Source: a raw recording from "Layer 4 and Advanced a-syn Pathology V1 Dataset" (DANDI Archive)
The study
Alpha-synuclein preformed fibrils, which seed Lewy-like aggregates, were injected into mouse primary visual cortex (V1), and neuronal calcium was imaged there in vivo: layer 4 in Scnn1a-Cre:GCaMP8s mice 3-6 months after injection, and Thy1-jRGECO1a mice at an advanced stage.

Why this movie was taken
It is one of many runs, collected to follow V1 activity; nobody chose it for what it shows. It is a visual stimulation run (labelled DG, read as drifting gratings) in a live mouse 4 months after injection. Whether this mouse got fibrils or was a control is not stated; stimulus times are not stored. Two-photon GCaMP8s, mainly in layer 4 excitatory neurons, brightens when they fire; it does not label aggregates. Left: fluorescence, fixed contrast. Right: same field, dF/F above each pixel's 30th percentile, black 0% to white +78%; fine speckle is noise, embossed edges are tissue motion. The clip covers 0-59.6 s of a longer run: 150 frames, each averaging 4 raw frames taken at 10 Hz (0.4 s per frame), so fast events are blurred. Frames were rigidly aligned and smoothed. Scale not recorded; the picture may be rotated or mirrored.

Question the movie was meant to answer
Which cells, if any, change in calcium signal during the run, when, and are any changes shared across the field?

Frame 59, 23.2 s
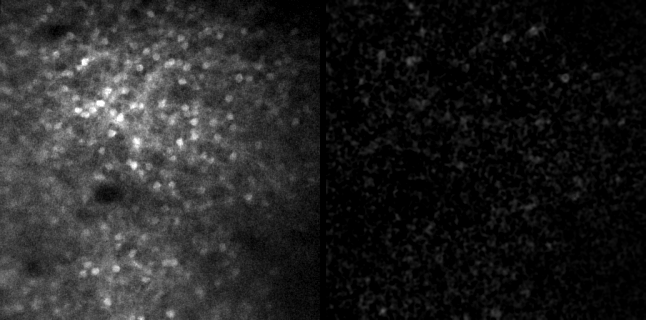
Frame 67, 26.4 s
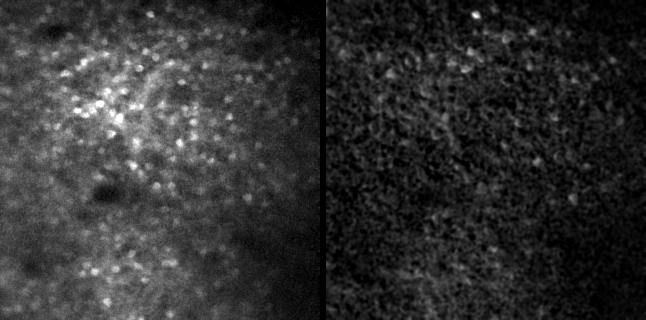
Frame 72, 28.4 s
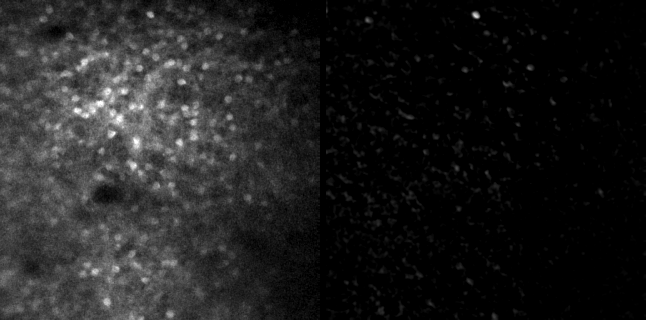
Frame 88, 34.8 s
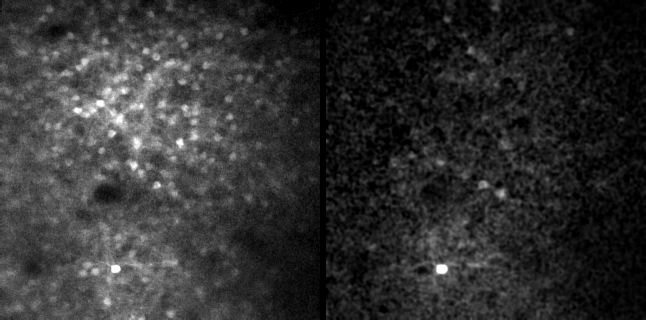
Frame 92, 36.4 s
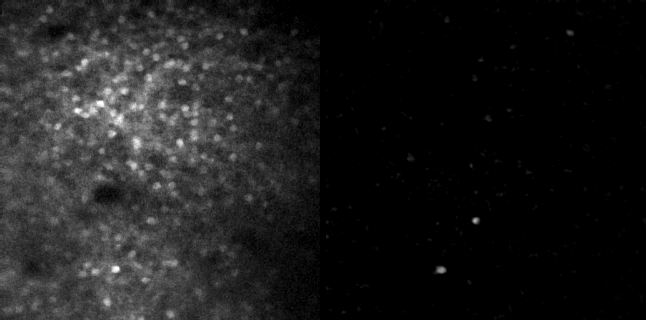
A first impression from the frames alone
One neuron escalates over tens of seconds: weak flickers, then stronger bouts, then about 7 s of near-continuous saturation. Seen: this soma is faintly raised at 16.8, 25.2 and 38.8 s, distinct at 40.0 s, weak at 44.0 s, bright at 45.2 and 47.6-48.0 s, at or near the display limit from 49.2 to about 56 s, then fading. It stays bright while the neuropil swings low (48.0, 52.4 s). Inference: the slow build-up looks more like rising excitability or a long intrinsic or local recurrent state than a response to a few-second grating. Hyperexcitability, a very broadly tuned cell, or slow axial drift of a bright soma into focus are alternatives. The early flickers are weak, and movement at 25.2 s could produce that one.

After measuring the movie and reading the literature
One visual neuron stays active for many seconds
One mouse visual-cortex neuron goes from brief weak signals to about ten seconds of strong activity during a visual run, but the same neuron has an even longer bout in a run labelled spontaneous, and about half of the comparable long-bout cells also rise beforehand, so a special build-up of excitability is not shown.

Two needed tests could not be run: stimulus locking with real stimulus times, and the full 10-Hz run. Treatment is also unknown.

A cortical neuron can be quiet for much of a minute and then be active for many seconds. Here one neuron does so. At y=103, x=100 the calcium signal shows short events from 12.4 s, then stays up from 44.4 s to the end, at the display ceiling about 49.6-54.4 s. It has the longest or second-longest bout of 326 cells at five thresholds. Surrounding pixels that never clip show the rise, and neighbours, image shifts and focus measures do not explain it. The observation stands, for one cell and one rise.

The interpretation, a slow escalation of excitability, does not. Event peaks before 44 s do not grow and the cell is near baseline at 30-38 s. Its mean does creep upward, and no other cell correlates as strongly with time (0.80). But the early creep shrinks from rho 0.58 to 0.32 without ring subtraction. Among 44 cells in five movies with a long bout and enough prior record, 23 also rose in the ten seconds before it. One-minute excerpting can also turn one slow fluctuation into a trend.

The useful result is recurrence. In the spontaneous run of the same field, the same soma, within about 0.7 px, has the longest bout of 329 cells, 16 s. It is confined to that soma and survives the halo check. That trace is not free of precursors: an earlier bout and a weak event come first, then a one-frame step from 4 to 55%. Over 256 matched cells, bout duration correlates between runs, rho 0.34, a modest sign that being prone to long bouts is partly a trait. Long bouts also occur in two other mice, 1965 and 1085.

A visual cause remains possible. A 4-s folding test picks up many cells in the other grating movies (23/58, 15/57, 54/115), 6/35 here and 1/41 in the spontaneous run; this cell does not fold (p=0.41). A cell tuned to one direction would escape that test. State and intrinsic persistence are inferences.

The nearest opened paper follows the same layer 2/3 V1 neurons in spontaneous and evoked sessions (PMC8376248). Fibril-injected cortex is known to be more active (PMC8643497). No source paper was found. What remains new is one more highly active cell, in two runs: ordinary, unless full recordings show ramps repeating before repeated bouts.

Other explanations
1) Progressive rise in excitability (first reader's inference), about 5%: for, rho 0.80, highest of 326. Against: one ramp; events before 44 s do not grow; 23 of 44 long-bout cells rise beforehand. The circular-shift result in a check mostly restates that the bout falls late and is not counted.
2) Visual response, tuned or broadly tuned, about 15%: the per-cell 4-s folding test finds 23/58 active cells (mouse 1965), 15/57 (1085), 54/115 (rec_16239229), 6/35 here and 1/41 in the spontaneous run, so it detects a stimulus-like cadence; target p=0.41 here, 0.31 spontaneous. A cell tuned to one direction would not fold at 4 s, so this does not exclude a tuned response. A longer bout in the spontaneous run makes gratings unnecessary if the run label is right.
3) Axial drift, motion or bleaching, about 3%: neighbours, shifts and block images argue against in both runs.
4) Overlap with the cell at (110,93), about 2%: that cell's net trace falls while the target rises (a check for the spontaneous run).
5) Fibril-related hyperexcitability as an upstream cause: not testable; treatment unknown and aggregates not labelled.

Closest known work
Nearest opened: PMC8376248 (passages): layer 2/3 mouse visual cortex, same neurons in spontaneous and evoked sessions; about 42% (spontaneous) or 37% (evoked) of active neurons recur five minutes later. Same: some cells recur between runs. Differs: layer, repeated sessions of one type, no long single-cell bout described in passages read. Left as new: only that this one layer 4-line cell had 10-s and 16-s bouts in two runs.
PMC8643497 (passages): fibril-seeded mice, awake layer 2/3 somatosensory cortex, more spontaneous activity and larger transients, unchanged kinetics. Differs: area, layer, injection site, known controls, population measures.
PMC5030095 (passages): running modulates layer 2/3 and 4 cells in V1 during visual stimulation, excitatory cells largely not in darkness. A state lead only; running is not recorded here.
PMC6458908 (opening only): infraslow single-neuron spiking and arousal in mouse prefrontal cortex.
PMC4689513 (opening only): commentary on intrinsic persistent firing; mechanistic lead only.

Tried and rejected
A check and the target-trace parts of a check had an 8-bit overflow; discarded and redone in checks. The left-panel soma mean is display-clipped; halo pixels used instead. My earlier folding test (p 0.34-0.84 over 3.2-10 s) had no positive control; it was replaced by a check with controls. I withdraw the earlier wording that the spontaneous bout started from silence with no precursor. A 10.7-s population peak in this movie (ratio 21) is uninterpreted: under six cycles and possibly from detrending. Mouse 1001 was not scored; its line was cut off in a check. The pre-bout count uses the longest bout at a 25% threshold, so fragments of one long bout can count as build-up, for the target as for the rest.
Processing: projection and averaging cannot create a rise in one soma, but 4-frame averaging hides spike bursts and sets onset time to about 0.4 s. The 30th-percentile baseline comes from the clip itself and zero-clips low values, and the display ceilings truncate peaks. The clip starts at raw frame 10 of 1500 and ends with the cell still raised, so excerpting could make one fluctuation look like a trend. This is a real weakness of the ramp claim.

